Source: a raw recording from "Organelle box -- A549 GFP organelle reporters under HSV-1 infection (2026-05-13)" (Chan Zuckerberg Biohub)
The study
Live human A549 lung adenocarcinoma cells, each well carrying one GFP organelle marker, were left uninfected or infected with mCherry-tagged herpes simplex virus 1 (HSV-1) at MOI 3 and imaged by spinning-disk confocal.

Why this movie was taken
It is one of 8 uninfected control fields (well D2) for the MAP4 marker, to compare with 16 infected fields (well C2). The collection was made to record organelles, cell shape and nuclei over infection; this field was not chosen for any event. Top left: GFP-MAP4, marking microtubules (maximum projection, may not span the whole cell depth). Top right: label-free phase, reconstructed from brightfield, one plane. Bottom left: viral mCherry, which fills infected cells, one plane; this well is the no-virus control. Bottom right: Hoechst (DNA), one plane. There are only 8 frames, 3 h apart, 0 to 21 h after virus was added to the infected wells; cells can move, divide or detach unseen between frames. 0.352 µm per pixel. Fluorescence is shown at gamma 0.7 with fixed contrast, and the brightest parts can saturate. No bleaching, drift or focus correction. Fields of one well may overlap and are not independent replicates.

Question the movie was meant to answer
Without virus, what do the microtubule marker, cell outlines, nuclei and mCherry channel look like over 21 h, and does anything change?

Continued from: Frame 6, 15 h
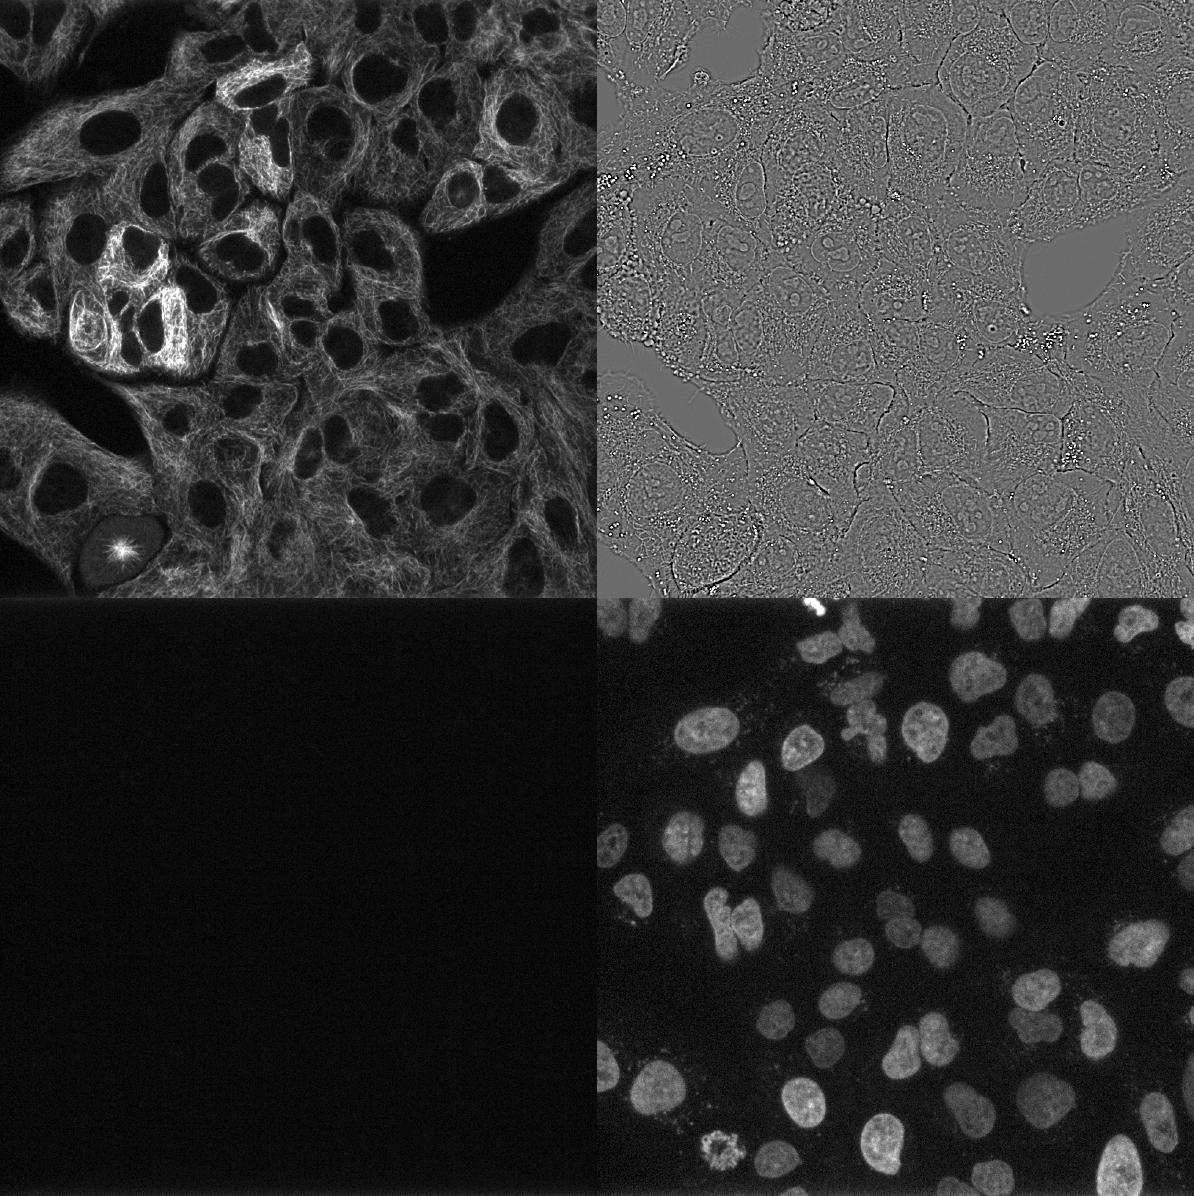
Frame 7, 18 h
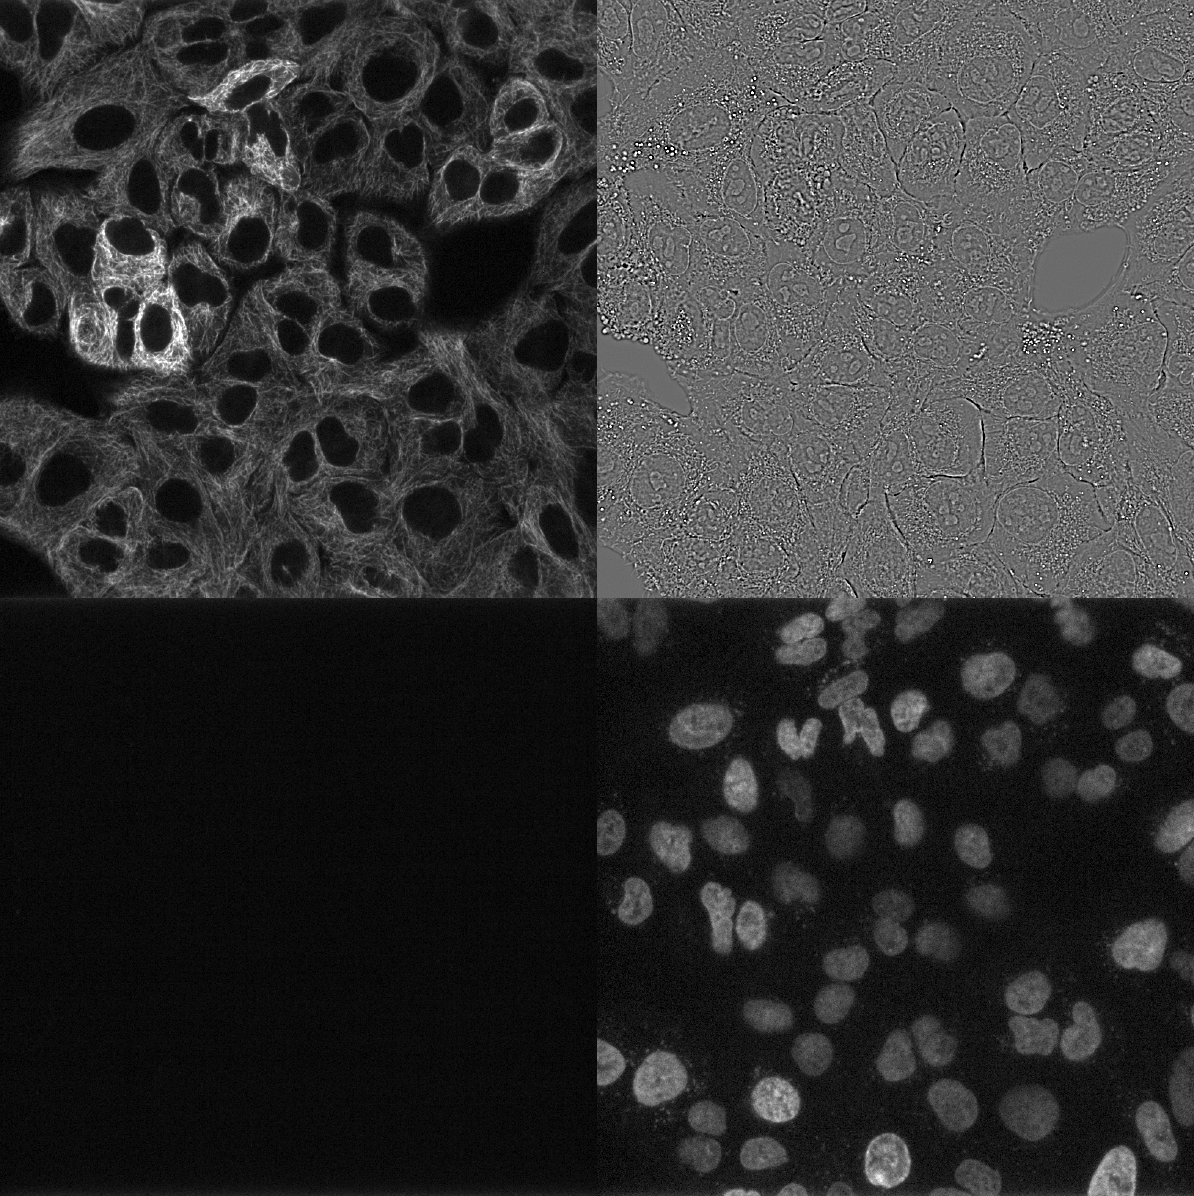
The islands are still proliferating and closing up. The lower-edge cell with the chromosome ring has divided: two compact nuclei about 12 to 13 µm apart sit in its place, each with a rebuilt MAP4 network. This supports the end-on bipolar spindle reading at 15 h, since a lasting monopolar spindle would not separate the chromosomes. At the upper edge, two parallel elongated nuclei are probably daughters of the cell with condensed DNA. Two large interphase nuclei, one right of the upper bright cells and one in the upper-right group, have also become pairs after unseen mitoses.

Beside the bright cells, an oval nucleus is now V-shaped, with MAP4 bands in and around its cleft. Microtubules may be indenting it, but incomplete separation at an unseen division is equally possible.

Cells have filled the upper gap, advanced roughly 15 µm into the lower one and narrowed the right-hand opening, probably through spreading plus added daughters. mCherry remains at background, so these changes need no virus.

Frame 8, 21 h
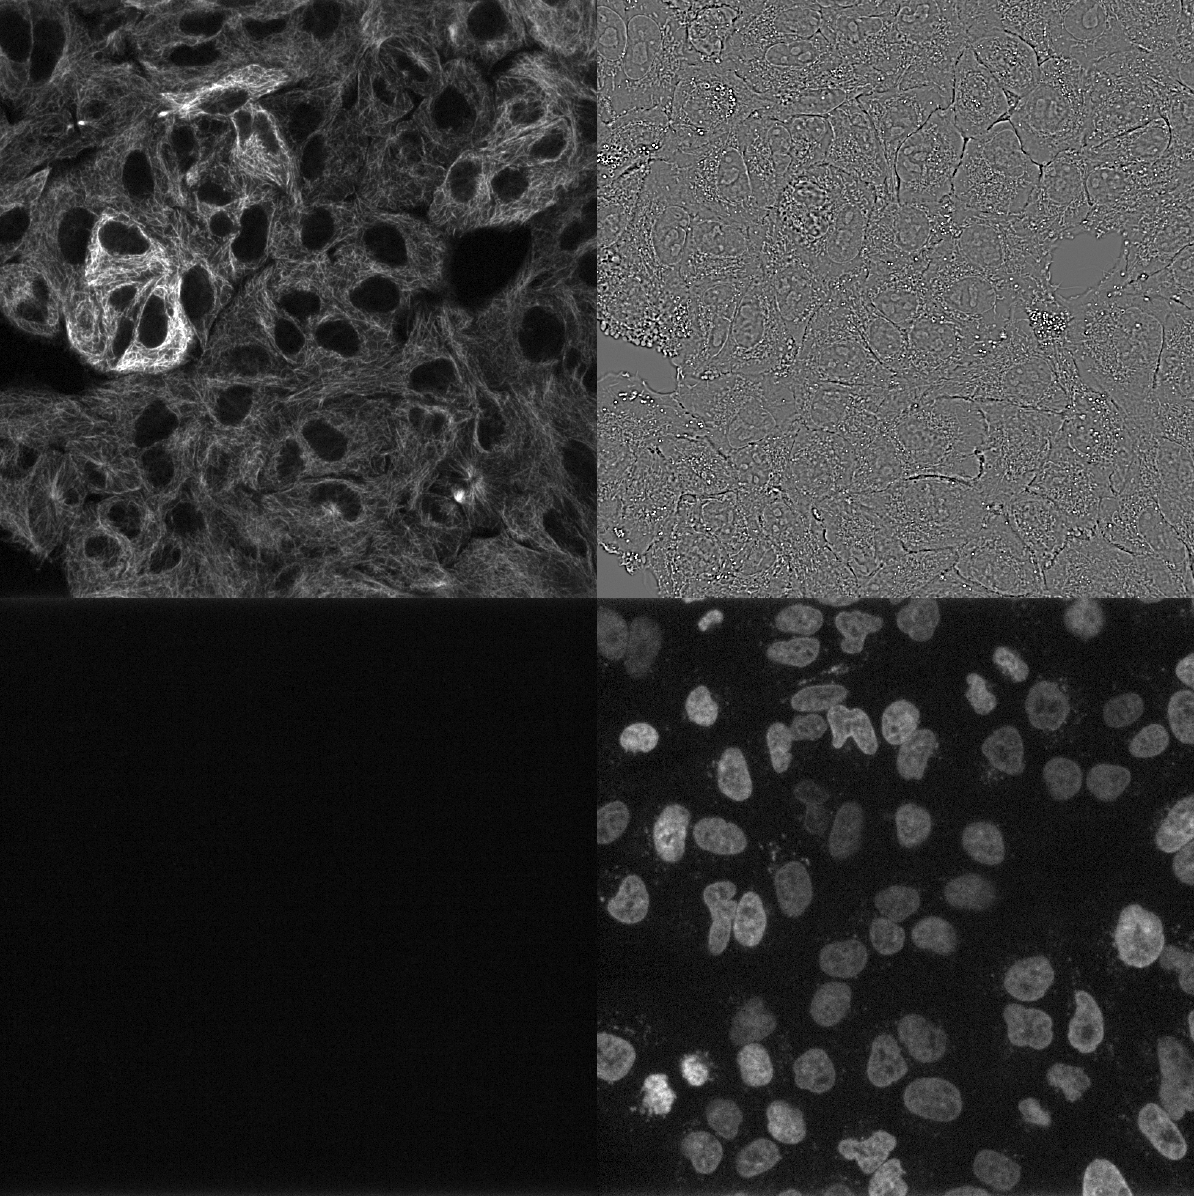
The control islands finish the series still dividing and closing their gaps. At least six single nuclei have become pairs since 18 h: two near the upper edge and four in the lower island. The lower-left pair is the most recent, with bright, compact, ragged DNA about 14 to 15 µm apart, as expected just after anaphase. Two other pairs have an intense MAP4 spot midway between the daughters, probably the bundled microtubules of a midbody. Their cytoplasm is rebuilding arrays while abscission is apparently still pending. At the upper edge another cell has rounded up around a compact, curved DNA bar and is probably in mitosis, though its stage is unclear.

The V-shaped nucleus is now two separate nuclei, which favours incomplete separation at 18 h over indentation by microtubules. The neighbouring lobed nucleus and those in the brightest cluster remain lobed, so this shape can persist.

The right-hand opening has narrowed by about 10 µm and lost half its area. More filaments now cross the nuclei, but nuclear focus also changed, so this need not be remodelling. mCherry stays at background: over 21 h, division, spreading and irregular nuclei all occur without virus.

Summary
This field follows uninfected A549 islands growing toward confluence. Interphase cells keep MAP4-decorated microtubules around the nucleus and out to their margins throughout, and dismantle that array only to divide. Mitotic cells show diffuse MAP4 with compacted DNA (3, 12 and 15 h), filament bundles in an anaphase spindle (6 h), a bright focus inside a chromosome ring (15 h), and probable midbodies between daughters (9 and 21 h). By the next frame daughters usually have a rebuilt array, so recovery takes under 3 h. In other work, CDK1 phosphorylation weakens MAP4 binding until anaphase, which fits this sequence. Division runs through the whole series, with mitotic or just-divided cells in every frame after 0 h. Nuclei in view rise from roughly 45 at 0 h to roughly 70 at 21 h by my count, though migration across the field edge may contribute. Daughters and spreading cells close the upper gap by 18 h, and cell-free area falls from about 30% to 3% of the field by 21 h. Transient thick MAP4 bundles lined the closing lower gap at 9 h.

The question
The movie answers this clearly for one field. Viral mCherry stays at background in all eight frames, as it does in two other control fields, whereas in one infected field it rises from 6 h. Interphase microtubule networks persist while cells become more crowded. MAP4 over the nuclei rises and falls between frames, higher at 15 and 21 h than at 12 and 18 h; a second control field shows the same alternation, so a shared focus shift is more likely than remodelling. Outlines change most, from islands with wide gaps (0 h) to a nearly continuous sheet (21 h). Nuclei multiply, and some are lobed or paired from 0 h onward, so these shapes cannot by themselves signal infection. The answer is partial for dynamics, because 3 h gaps hide most divisions. Two other fields of this well fill in similarly, but one well cannot show how typical it is. What HSV-1 changes has to come from the infected fields.

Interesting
1. Lobed nuclei, including those in the brightest MAP4 cells, persist for hours. At 9 h one such cell appears to have divided faultily: its dumbbell-shaped DNA held about as much Hoechst signal as the single nucleus before it. Excess MAP4 could disturb division, but dimmer cells are lobed too; low confidence. Test: score nuclear shape against GFP level, with parental cells and faster imaging.

2. A micronucleus lasted from 0 to 12 h, then was no longer visible at 15 h when its cell had probably divided. Its chromatin may have rejoined a daughter nucleus, the minority fate in HeLa cells [PMC7502055]. The persistence is fairly sure, the fate is not. Test: image z-stacks every few minutes with labelled histone and lamin.

3. Small Hoechst-positive puncta around nuclei become more numerous, from about 20 detected at 0 h to about 130 at 21 h, and two other control fields show the same rise. They could be dye in lysosomes, mitochondrial DNA, debris or mycoplasma. I am fairly sure of the increase in detected puncta, though sharper Hoechst focus and more cells contribute, and do not know their identity. In one infected field they rose until 6 h and then declined. Test: co-stain lysosomes and mitochondria, run mycoplasma PCR, and image with the dye added late.

